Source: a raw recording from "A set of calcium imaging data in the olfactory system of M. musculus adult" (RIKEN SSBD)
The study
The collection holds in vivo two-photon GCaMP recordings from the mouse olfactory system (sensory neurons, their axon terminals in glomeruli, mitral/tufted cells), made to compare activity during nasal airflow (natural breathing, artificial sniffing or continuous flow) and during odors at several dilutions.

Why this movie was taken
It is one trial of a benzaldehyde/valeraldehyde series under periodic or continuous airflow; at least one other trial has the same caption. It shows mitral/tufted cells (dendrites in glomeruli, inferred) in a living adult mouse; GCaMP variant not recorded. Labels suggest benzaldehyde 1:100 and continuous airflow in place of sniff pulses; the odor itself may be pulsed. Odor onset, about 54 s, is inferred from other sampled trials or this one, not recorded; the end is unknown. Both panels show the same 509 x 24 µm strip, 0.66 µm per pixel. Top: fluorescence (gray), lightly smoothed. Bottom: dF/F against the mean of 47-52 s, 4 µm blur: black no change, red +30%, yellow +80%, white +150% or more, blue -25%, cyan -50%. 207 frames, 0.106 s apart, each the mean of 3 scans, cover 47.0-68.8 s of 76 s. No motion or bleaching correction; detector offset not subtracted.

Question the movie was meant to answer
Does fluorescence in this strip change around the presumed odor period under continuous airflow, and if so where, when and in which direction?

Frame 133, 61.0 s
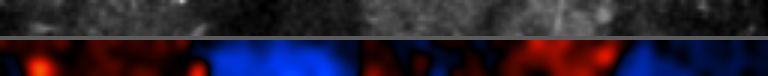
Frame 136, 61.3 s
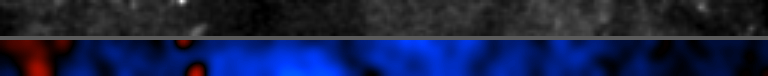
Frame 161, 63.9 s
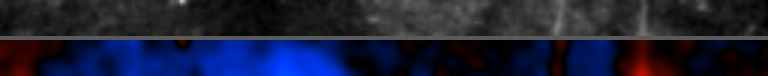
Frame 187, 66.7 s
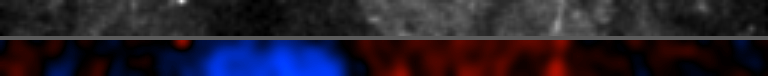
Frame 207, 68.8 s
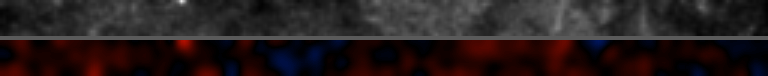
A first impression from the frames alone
Suppression lifts within about a second, 7-8 s after the last volley. Frames: calcium stays near -16% to -20% through about 67.8 s, is still clearly low at 68.2 s, and is around baseline at 68.8 s, with raw fluorescence brightening. Neighbours recovered gradually and earlier. According to the earlier notes, a second trial with the same label recovers at almost the same time although its onset was slightly earlier. Inference: a plateau followed by accelerating release resembles a threshold crossing (odor clearing, sensory neurons leaving block, tonic firing restarting) more than exponential decay. Locking to the trial clock would instead suggest an unrecorded airflow or valve event.

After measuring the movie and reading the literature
Silenced glomerulus switches back on abruptly after odor
In two of two recordings with strong benzaldehyde, apparently from the same mouse, the spot in the olfactory bulb that responded first stayed dark and flat for about seven seconds after the last response pulse, then brightened to about its starting level within about a second, for a reason these movies cannot settle.

What is missing comes first. The cause cannot be tested here: there is no sensory-terminal imaging, odor trace, dose or duration series, or blank trial. Everything below rests on two benzaldehyde trials in one field.

The observation holds in 2 of 2 trials and both lobes. One glomerular territory responds first, by about a frame, bursts once and goes dark while its neighbours keep pulsing. After the last volley, near 60.8 s, it stays on a flat floor, changing by less than 0.01 baseline units per second from 64 to 67.3 s. It leaves the floor near 68.0-68.2 s, is half recovered at 68.4-68.6 s, and is at or near baseline in the last frame. The unclipped colour panel agrees.

Recovery accelerates. In 4 of 4 lobe traces a rise with an e-fold time of 0.38-0.49 s fits far better than ordinary relaxation. Two neighbouring regions do the opposite, relaxing with time constants of 1.6-1.9 s in 4 of 4 traces; a third recovers nearly linearly. Averaging three scans per frame limits timing to about 0.1 s but cannot create a seven-second plateau or a rise spread over six frames or more. The excerpt does matter: it ends at the crossing, so the final level and any overshoot are unseen. The fixed strip limits focus control, although the rest of the field stays correlated at 0.98.

Two results narrow the claim. Region 60-190 also rises, by 0.16-0.18, in both trials, and columns 390-480 fall in trial 96, so the release is strongest in the territory but not confined to it. And clock locking is unresolved: volleys differ by 0.15-0.18 s between trials, half-release by 0.05 s, but the difference ranges from -0.04 to 0.22 s with level and sub-region. A clock-fixed valve with reproducible washout would align to the clock anyway.

Against a general airflow event, 3 of 3 valeraldehyde trials show no rise at that time in any region. In the one with continuous airflow the territory follows the volleys, undershoots to about -0.5 and rebounds.

My preferred cause, about 55% and inferred, is loss of tonic input because benzaldehyde over-drives this glomerulus's sensitive sensory neurons, with input returning as odor clears. PMC8059884 supports input loss; PMC11908152 favours circuit inhibition for sensitive glomeruli, so inhibition of the output cells stays at 25%. A threshold is consistent but undemonstrated, because a calcium floor makes a smoothly fading cause look abrupt.

Nearest known: post-odor suppression of responders in PMC13066794. What is left as new is the flat floor and accelerating release. The source paper was not found.

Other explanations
1. Long circuit or intrinsic inhibition of mitral/tufted cells (intraglomerular GABA, afterhyperpolarisation), about 25%. For: local, follows a strong burst; neighbours show shorter undershoots. Against: neighbours with larger sustained responses (+1.1 to +2.0) recover by 63.6-66.3 s in 2 of 2 trials; PMC8059884 reports suppressive mitral/tufted calcium nearly always with suppressed glutamate.
2. Lateral inhibition as sole cause, about 5%. Against: neighbour volleys end near 60.8 s, silence lasts to 68 s. For: in trial 96 columns 390-480 fall as the territory recovers; not in main.
3. Clock, airflow or valve event near 68 s, about 10%. For: volleys differ by 0.15-0.18 s between trials, half-release by 0.05 s (bootstrap -0.01 to 0.13) and 70-80% release by -0.02 s; 60-190 rises in the same window in 2 of 2. Against: no rise in any of 7 regions in 3 of 3 valeraldehyde trials; 500-610, airflow-modulated in the periodic trials, does not rise. The 30% level gives a 0.11 s lag, lobe L alone 0.11 s at half level and sub-regions -0.04 to 0.22 s over all levels, so clock against response locking is unresolved. A clock-fixed odor valve with reproducible washout would also align to the clock.
4. Focus, motion, splice, bleaching or clipping, about 2%.

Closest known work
Nearest: PMC13066794 (opened, passages read): in mouse mitral/tufted glomerular dendrites and locust projection neurons, activity after odor offset is anticorrelated with the odor response and odor information lasts many seconds. Same: responders suppressed for seconds after odor. Left as new: one glomerulus held flat for about 7 s, ending in an accelerating release, in 2 trials.
PMC8059884 (opened, passages read): mitral/tufted suppression nearly always with reduced glutamate input; adaptation grows with concentration. Supports input loss; no multi-second plateau and release in the passages read.
PMC11908152 (opened, passages read): sensitive glomeruli tend to have non-monotonic output; responses during odor, and it favours circuit inhibition over adaptation, which is against my preferred cause.
PMC9925048 (opened, passages read): locust receptor neurons with inhibitory and offset motifs; other species and cell type.
PMC6597857, PMC5890244, PMC7335155: opened, passages read; inhalation-linked suppression, sister-cell diversity and receptor antagonism, none about release.
PMC7485133 (opened): searched for the source study, no match.

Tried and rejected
Focus change, drift, duplicated frames, black-level clipping: not supported. Line, quadratic, hinge and ordinary exponential relaxation: fit worse. Filtered step and ramp: worse, but their time constant sat at the 5 s bound, so they are weak evidence. For lobe L in main the ramp is within 1.5 AIC units of the accelerating rise. Aligning by response onset or last volley against trial clock: unresolved, two trials, 0.15-0.18 s offset, 0.106 s frames, results vary with level and sub-region. A wave across the territory: L leads R by 0.1-0.2 s at half level, too close to frame time. Apparent late rises in the periodic trials (0.12-0.28) vanish once one sniff cycle is averaged (-0.05 to -0.02). My first reading, that the release is confined to the territory, is dropped because 60-190 also rises.

